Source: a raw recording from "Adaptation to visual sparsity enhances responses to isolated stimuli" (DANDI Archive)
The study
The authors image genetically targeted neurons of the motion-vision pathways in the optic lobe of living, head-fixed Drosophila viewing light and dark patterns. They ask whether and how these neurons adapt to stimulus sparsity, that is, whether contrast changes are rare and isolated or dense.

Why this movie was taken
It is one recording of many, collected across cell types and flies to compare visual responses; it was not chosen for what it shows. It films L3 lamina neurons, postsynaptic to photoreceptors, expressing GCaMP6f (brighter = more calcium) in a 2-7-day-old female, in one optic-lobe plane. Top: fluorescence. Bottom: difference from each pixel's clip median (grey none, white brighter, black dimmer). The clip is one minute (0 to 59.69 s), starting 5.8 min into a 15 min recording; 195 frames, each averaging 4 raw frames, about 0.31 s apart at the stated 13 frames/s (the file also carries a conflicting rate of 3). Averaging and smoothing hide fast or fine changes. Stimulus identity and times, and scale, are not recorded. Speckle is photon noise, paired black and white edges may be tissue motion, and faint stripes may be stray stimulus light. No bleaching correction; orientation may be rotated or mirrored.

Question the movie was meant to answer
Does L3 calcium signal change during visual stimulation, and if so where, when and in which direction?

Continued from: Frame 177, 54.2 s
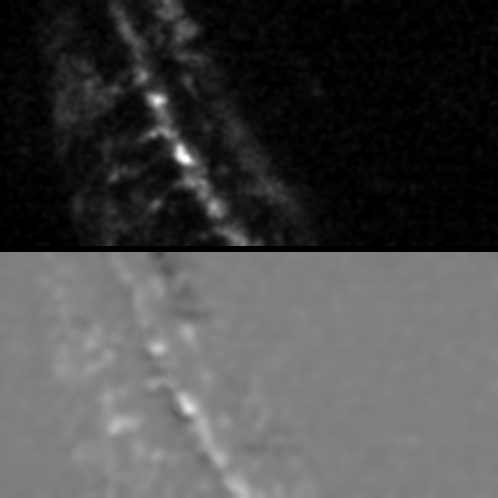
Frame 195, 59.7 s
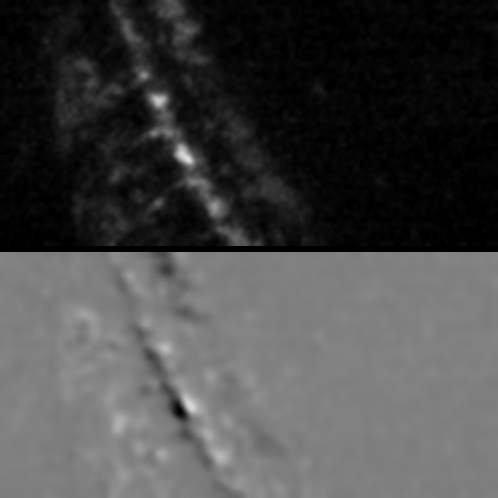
The L3 terminals probably came down from their high state and then showed only brief rises. The row was within 3% of its clip median at 54.5-55.1 s and about 11% below it at 55.4 s. It rose to about 15% at 56.0 s, was back at its median by 56.3-56.6 s, rose again to 18% at 56.9 s and eased to -1% by 57.8 s. If these rises are calcium, brief dimming could have relieved histamine inhibition and returning light restored it. The opposite band has sunk 10-20% below its median, and it recovers partly during the rises, so slow focal drift probably contributes. At 58.8 and 59.4 s the process-side patch flashed over a displaced row, and at 59.7 s paired edges mainly show tissue shift.

Over the minute, L3 calcium probably had three main states: high from the start to 11.4 s, about 21% above the median; mostly low from 12.0 to 45.8 s, about 12% below it on average, with brief shared rises and deepest at 17-18.5 s; and high again from 46.2 to about 54 s. The possible stray-light stripes strengthened at 11.7 s and weakened at 46.2 s, the frames in which the row fell and rose. This is the sign expected if light hyperpolarizes L3, but two coincidences without recorded stimuli do not prove it, and adaptation to sparsity cannot be judged.

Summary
L3 neurons carry luminance and darkening signals from the photoreceptors to the medulla. From other work, light releases histamine onto L3 and hyperpolarizes it. Dimming relieves this inhibition, so calcium enters the terminals and promotes acetylcholine release (PMC8967382, PMC11450186).

Here a row of GCaMP6f-labelled beads, probably L3 terminals in medulla layer M3, passed through three states shared across columns. It stayed above its clip median in every frame to 11.4 s (about 21% on average), fell within about 0.6 s to 20% below it, and stayed mostly low until 45.8 s. It rose again at 46.2 s, peaked at about 38% at 48.3 s and declined to its median by about 54.5 s. Brief rises, mostly lasting one to four frames, interrupted the low state (for example 23.1, 30.8, 36.0 and 40.3 s). These changes are probably largely calcium: they survive alignment of the tissue and reverse, which argues against sideways motion and bleaching. Falls of about half per 0.3 s frame suit GCaMP6f and occur in other L3 recordings of this set. Focus probably shaped some brief peaks, especially in the process-side patch, by an unknown amount.

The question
Yes, L3 signal changed in both directions; whether vision caused it is supported but not proven. The changes involve the terminal row, linking processes and process-side patch and spots (which change by a larger fraction), while most of the opposite band changes little. The main fall is at 11.4-12.0 s and the main rise at 45.8-47.1 s. Faint stripes outside the tissue, possibly stray stimulus light, strengthened at 11.7 s and weakened at 46.2 s, the frames in which the row fell and rose, so calcium was higher when the light was probably dimmer. That is the expected sign for L3. It is indirect, rests on two transitions, and the stripes do not follow the brief swings. Frames 0.0 and 59.7 s mainly show displacement. Without stimulus times, the movie cannot show whether L3 adapted to sparsity.

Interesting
1. Most of the opposite band hardly joins the slow states, yet two small spots between it and the row swing with the terminals, from roughly 50% above to 33% below their medians. They may be branches of L3 or other labelled neurites, while the band's own slow sinking after about 50 s looks like focal drift. Moderate confidence in the contrast, low in identity. Test: volumetric imaging with a calcium-insensitive red marker, plus sparse labelling.

2. The high states lasted at least 11.4 s and about 8 s, whereas brief rises in the low state came about 1-2.5 s apart. L3 might combine a sustained luminance signal with faster responses to contrast, and the second high state declined from its peak as adaptation might produce; behavioural state or small movements in depth might instead drive the brief swings. Moderate confidence for the slow states, low for the brief ones. Test: long and brief dark steps with recorded timing, a photodiode trace and behavioural tracking.

3. The tissue repeatedly returned to similar displaced positions: the edge pattern at 0.0 s recurs at 1.2, 3.4, 4.3-4.6 and 11.1 s, and again at 53.2-53.8 s, more closely than at 59.7 s. The brain may shift between preferred positions during the fly's movements. Recurrence is clear; the cause is a guess. Test: film legs and proboscis while imaging the red marker.

